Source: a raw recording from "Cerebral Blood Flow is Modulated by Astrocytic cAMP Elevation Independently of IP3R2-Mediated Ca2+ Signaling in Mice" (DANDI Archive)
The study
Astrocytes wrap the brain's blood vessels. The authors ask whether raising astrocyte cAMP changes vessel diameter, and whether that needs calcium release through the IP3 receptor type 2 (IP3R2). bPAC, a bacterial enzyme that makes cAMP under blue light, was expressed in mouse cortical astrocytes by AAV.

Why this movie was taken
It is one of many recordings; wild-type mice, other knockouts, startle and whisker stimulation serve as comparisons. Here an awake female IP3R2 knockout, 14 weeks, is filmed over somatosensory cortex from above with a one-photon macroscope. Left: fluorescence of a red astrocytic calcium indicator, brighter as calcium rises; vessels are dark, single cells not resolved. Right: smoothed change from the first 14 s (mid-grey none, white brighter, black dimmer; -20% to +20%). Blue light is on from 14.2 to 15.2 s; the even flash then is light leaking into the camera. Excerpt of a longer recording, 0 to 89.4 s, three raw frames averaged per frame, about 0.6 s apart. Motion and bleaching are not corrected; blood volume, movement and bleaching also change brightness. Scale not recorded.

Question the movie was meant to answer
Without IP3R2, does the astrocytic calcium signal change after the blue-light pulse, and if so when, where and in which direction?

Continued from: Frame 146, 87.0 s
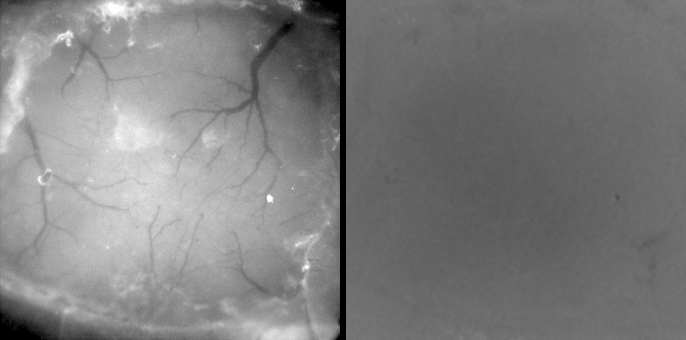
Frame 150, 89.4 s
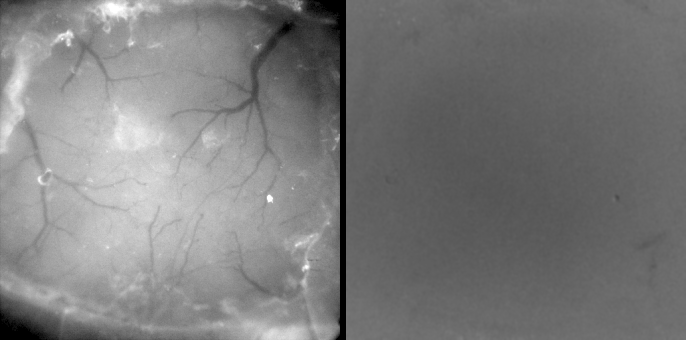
The astrocytes' pooled signal ends the excerpt still below rest. It lifts by about 1% at 87.6 s, then slips to about 6% below baseline in central cortex by 89.4 s, a swing similar in size to the resting fluctuations. The large vessels leave no clear trace in the map, so the coordinated vessel event near 82 s has reversed and no sustained dilation has followed the pulse.

Taken together, this cortex without IP3R2 shows one brief rise of about 8%, strongest in central and lower-left tissue from roughly 15.6 to 21 s, with a short, small darkening of the surface vessels from 16.8 to about 20.4 s, then a low, wavering signal from about 26 s. The rise probably reflects calcium from a route other than IP3R2, driven by cAMP or by arousal to the light. The later decline could be reduced calcium, but it also reaches the window edge and its waves move with the vessels, so blood volume is a strong rival; bleaching could add the slow slope but not the quick first drop. A single recording cannot separate these; a light-only control without bPAC would help.

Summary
Astrocytes wrap cortical vessels and combine receptor, cAMP and calcium signals. This mouse lacks IP3R2, the main astrocytic store-release channel, while light-driven bPAC should make cAMP directly. Before the pulse, the pooled calcium signal varied by only 1 to 2% and the surface vessels changed faintly and reversibly. The 14.4 to 15.0 s flash is leaked light. Once it ended, the signal rose in central and lower-left cortex from about 5% at 15.6 s to about 8% above baseline at 16.2 to 17.4 s, and returned to rest by about 22 s. Entry across the membrane or another store could supply such calcium, with pumps and exchangers clearing it. The surface vessels darkened slightly together from 16.8 to about 20.4 s, probably a brief gain of blood no larger than the resting swings, without measurable widening. From about 26 s the signal fell below baseline, wavered at roughly 1 to 5% low, and ended about 6% low in central cortex at 89.4 s. Later vessel changes were brief, probably vasomotion, arousal or focus shifts, and no sustained dilation appeared. cAMP itself was not measured.

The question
Partly answered. Without IP3R2, the astrocytic signal does change after the pulse: it rises briefly from 15.6 to about 21 s, most in central and lower-left cortex and least toward the right (16.2 to 17.4 s frames). It then falls below baseline from about 26 s, deepest in central cortex (30.6, 39.0, 52.8 and 89.4 s). The rise exceeds resting shifts and grows after the light ends, and the vessels do not brighten as they would if lost blood caused it, so calcium is probable. A second recording of this mouse rose by only about 3 to 4% in the same tissue, so the size varies. Arousal remains possible, although a startle session in this mouse, with unknown stimulus times, shows fluctuations below 1%. An indicator artefact is also possible, but the plateau to 17.4 s outlasts the under-one-second decay known for R-GECO1 (PMC3586699). The late fall cannot be assigned to calcium. Its waves reach the window edge and move with the vessels, so blood volume is a strong rival; bleaching fits the slow slope but not the quick drop at 25 to 31 s. Nor can one recording show that cAMP caused either phase.

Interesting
1. The rise ends within about six seconds, although bPAC-made cAMP probably lasts longer (cAMP-gated currents took about 10 s to halve in neurons, PMC8522238). Calcium entry may adapt, or arousal may drive the rise. Confidence is moderate for the time course and low for the cause. Test: image a cAMP sensor with calcium, add adrenergic blockers, and include light-only controls, which matter doubly because blue light alone dilates cortical arterioles (PMC5290324).

2. The rise and the late fall overlap but do not share one map. The late loss scales closely with resting brightness, as blood absorption or bleaching of the whole glow would. The rise is centred below and to the left of the brightest patch, and a similar left-sided or lower-left bias appears in three other knockout recordings and one wild-type recording, so the supply of blue light may shape it. Confidence is moderate for the pattern and low for the cause. Test: map the blue light and bPAC expression, record without the pulse, and use a calcium-insensitive red protein with separate blood-volume imaging.

3. A central speck, visible at rest, brightens from about 30 s, is strongest at 33.6 to 35.4 s and fades by about 44 s, while the brain stays still and the surrounding tissue stays low. It could be one astrocyte or process with slow calcium activity that does not need IP3R2, or a particle moving through focus. Confidence is low. Test: two-photon imaging at that spot, with motion correction and repeated pulses.

